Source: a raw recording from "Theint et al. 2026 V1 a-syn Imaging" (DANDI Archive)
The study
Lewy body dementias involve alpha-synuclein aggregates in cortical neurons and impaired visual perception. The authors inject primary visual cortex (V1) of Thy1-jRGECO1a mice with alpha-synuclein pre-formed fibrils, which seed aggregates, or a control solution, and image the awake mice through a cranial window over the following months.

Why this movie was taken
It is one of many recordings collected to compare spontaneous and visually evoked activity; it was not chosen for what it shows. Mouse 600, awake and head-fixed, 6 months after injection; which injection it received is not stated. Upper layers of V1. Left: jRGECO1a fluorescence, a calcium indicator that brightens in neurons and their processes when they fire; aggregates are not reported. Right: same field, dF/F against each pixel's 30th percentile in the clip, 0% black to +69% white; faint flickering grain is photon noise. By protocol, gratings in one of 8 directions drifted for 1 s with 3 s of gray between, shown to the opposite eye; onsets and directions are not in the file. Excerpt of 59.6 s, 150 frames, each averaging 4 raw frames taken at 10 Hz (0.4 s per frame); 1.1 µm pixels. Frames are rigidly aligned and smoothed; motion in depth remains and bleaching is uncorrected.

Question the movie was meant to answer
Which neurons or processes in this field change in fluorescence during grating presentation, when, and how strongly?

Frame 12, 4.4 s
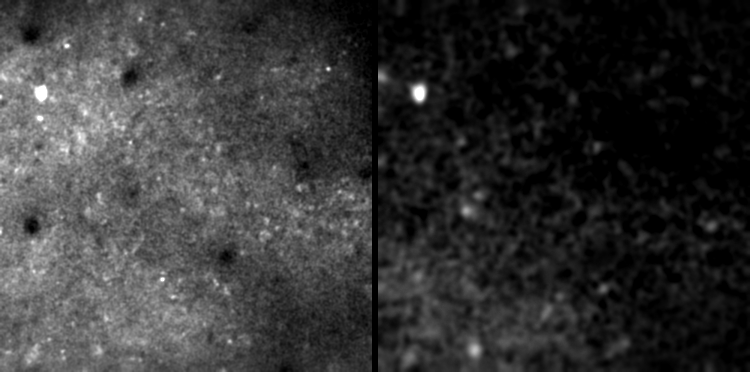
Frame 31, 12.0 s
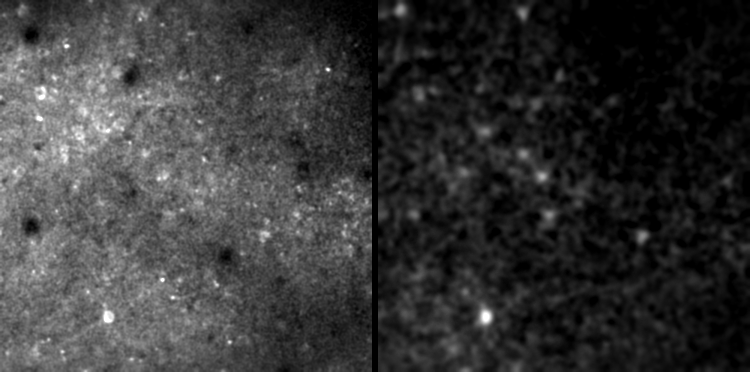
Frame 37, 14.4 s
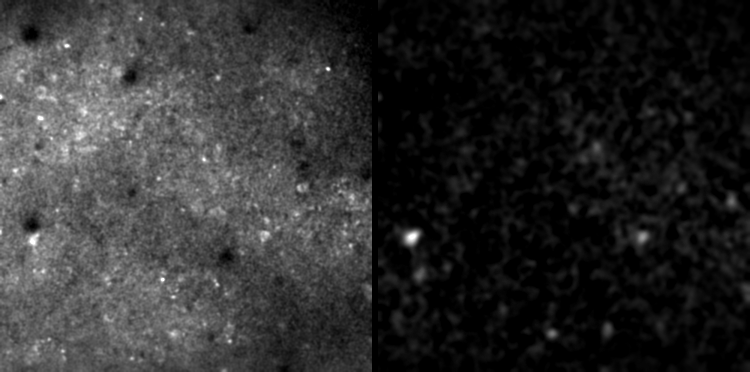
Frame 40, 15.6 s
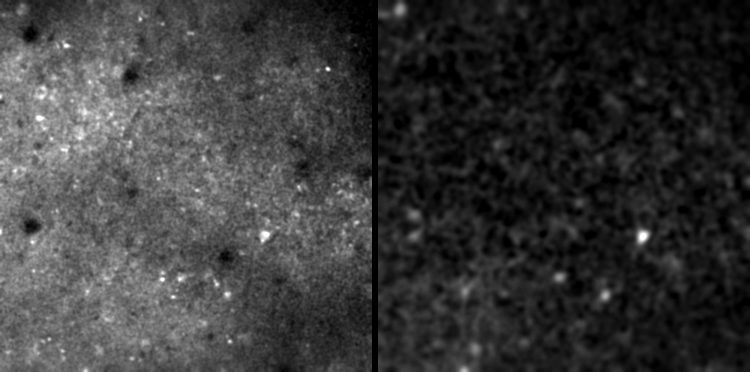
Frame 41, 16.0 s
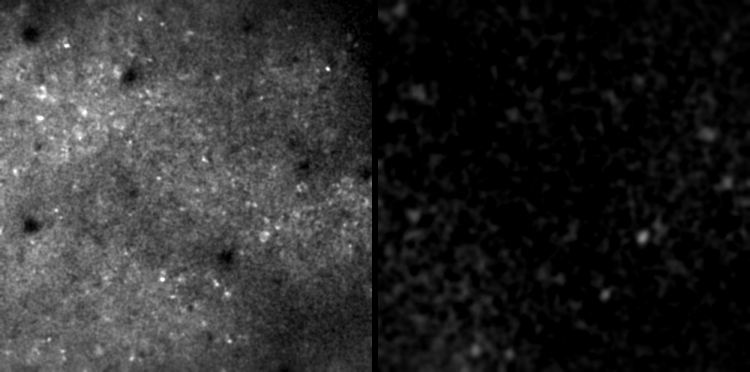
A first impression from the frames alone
Neuropil rises and falls with a consistent spatial lag, earlier on the speckled side and later below the vessel-side soma. Seen: as the field declines (4.4, 12.0, 16.0, 28.0, 32.0, 44.0 s) neuropil below the vessel-side soma stays raised while the opposite side is already dark. While it is low or recovering (14.4, 16.8, 34.0, 42.4, 50.8 s) the opposite side is raised first. The notes treat these gradients one by one as tilt or regional input; their order looks consistent across the cycle. Inference: input could reach the field as a travelling or retinotopically staggered wave, or two regions could respond to different grating phases. Stimulus-locked tilt from a body movement would also give a repeatable gradient. The order fails at 28.8 to 29.6 s, so it is not universal.

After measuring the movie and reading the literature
Background glow is uneven, without steady lag
In one mouse watching moving stripes, the background glow of nerve fibres rises and falls unequally in opposite corners of the imaged patch, but a shared signal without delay describes it better than a travelling one, and slight tilting of the tissue is not ruled out as a cause.

Cortical neuropil, the mesh of axons and dendrites between cell bodies, brightens and dims across this field while the mouse watches gratings. The first reader proposed a consistent delay, earlier on the upper right, speckled side and later at lower left.

The decisive tests of cause could not be run: there are no stimulus times or directions, no 10 Hz frames and no depth reference. The test of a delay could be run and came out against it. Predicting the upper-right signal from the lower-left works best with no shift (R2 0.22, against -0.02 at 0.8 s), and the best shift is within 0.1 s of zero in 6 of 6 movies. Single-cycle lags are positive in only 9 of 15 cycles, and all four quadrants dip in the same 0.4 s bin. Only the averaged 4 s component lags, by 0.82 s. A steady small lag in the same mouse a month earlier is nearly the same under a black screen.

What is seen is a regional difference. The upper-right minus lower-left signal varies by 3.7%, and 10 of 11 cited frames have the stated sign. It follows the 4 s cycle (p=0.0003), but not exclusively: 5.5 s fits slightly better. The common field signal is locked to 4 s in 4 of 4 grating movies and 0 of 2 black-screen movies, although one black-screen movie has a weak gradient near 4 s.

Cause is inferred. I favour unequal regional responses to gratings (about 50%) over tissue tilt or depth motion (about 30%). Full-strength optical dimming is excluded because steady puncta do not follow the neuropil at full gain; a partial share is not. Puncta track the gradient slightly above chance, which keeps tilt open. A direction preference is a weak lead: the pattern repeats at 16 and 32 s, but after correction for choosing the lag p is 0.040 here, and 2 of 4 grating movies pass 0.05. None of 61 active elements shows a strong repeat.

Processing can shape the impression. The right panel clips everything below baseline to black, so a few-percent gradient looks like one side switched off. Averaging four frames hides lags below about 0.2 s, rigid alignment leaves tilt and depth motion, and the excerpt holds only 15 cycles. The gradient itself was measured in the unclipped left panel.

The nearest paper opened, PMC5519560, already shows grating-driven neuropil in mouse V1 that differs between patches. The source paper could not be opened. This is an ordinary regional difference in a shared signal; no wave or stable delay is shown.

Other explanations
1. Tilt or depth motion, about 30%.
- For: steady puncta correlate with D above chance in the main movie (mean r2 0.0162, null 0.0095) and in 2 of 3 other grating movies and 1 of 2 black-screen movies (p=0.022). The image-match proxy repeats weakly at 16/32 s (r=0.13, p=0.013); removing it lowers the repeats of D from 0.32/0.38 to 0.26/0.30. The regional match difference is barely locked to 4 s (p=0.049).
- Against: the global match score is not locked (p=0.44), nor is local shear (p=0.85, 0.08). Raw repeats survive removal of the worst-matched fifth of frames (0.48, 0.48).

2. Multiplicative optics or blood absorption, about 8%. Steady puncta should scale with neuropil; slope -0.19 +/- 0.08 in the strict set, -0.14 +/- 0.07 in the looser set. Against this rejection: in the looser set the puncta gradient follows D at 0.33 +/- 0.14. An injected full gain adds 1.0 as it should, so full gain is excluded but a partial one is not.

3. Travelling or retinotopically staggered wave, about 5%. Only the averaged phase slope favours it; zero shift fits best.

4. Additive monitor light, under 3%. Non-active fine structure grows with neuropil (gain slope 0.56-0.85).

5. Slow spontaneous or arousal rhythm producing the gradient, about 5%. The 5.5 s fit and the near-4 s black-screen gradient keep it open.

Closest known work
- PMC5519560 (opened, passages read), the nearest. Same: two-photon neuropil in mouse V1 follows gratings more reliably than somata, is coherent across the field, and carries direction information that differs between patches, even at 100-250 µm radius; averaging all patches removes it. Differs: OGB/GCaMP6s, healthy mice, two directions, and no phase map in the passages read. Left as new: only that one diagonal difference in one field may repeat every 16-32 s, which is unproven.
- PMC4974656 (opened, passages). Cell tuning clusters with a length constant of about 40 µm; somata, shorter scale, no regular map seen.
- PMC10409754 (opened, passages). Grating edges induce regional orientation tuning in superior colliculus; a possible mechanism, other structure.
- PMC9376099 (abstract only). Visually evoked travelling waves, 30-50 and 3-6 Hz; far faster.
- PMC7318612 (abstract only). Axial motion artefacts in behaving mice.

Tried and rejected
- Fixed delay: zero shift fits best, R2 0.22 against -0.02 at 0.8 s.
- Mean-gradient cross-correlation asymmetry: not significant in the main movie (p=0.11-0.28).
- Full multiplicative gain: excluded by steady puncta with an injected-gain control; partial gain not excluded.
- Local image shear: no locking.
- Confirming direction tuning from cells: no repeat; the vessel-side element peaks at 6.4, 14.0, 18.4, 38.4 and 54.8 s among others, no clean 16 s series.
- Exclusive 4 s tuning of the gradient: not supported in the main movie.
- Same-place comparison of 5 and 6 months: the mean images differ; the 5-month grating and black-screen movies do share a field.
- Part of the a check output was cut off; the missing lags come from checks.

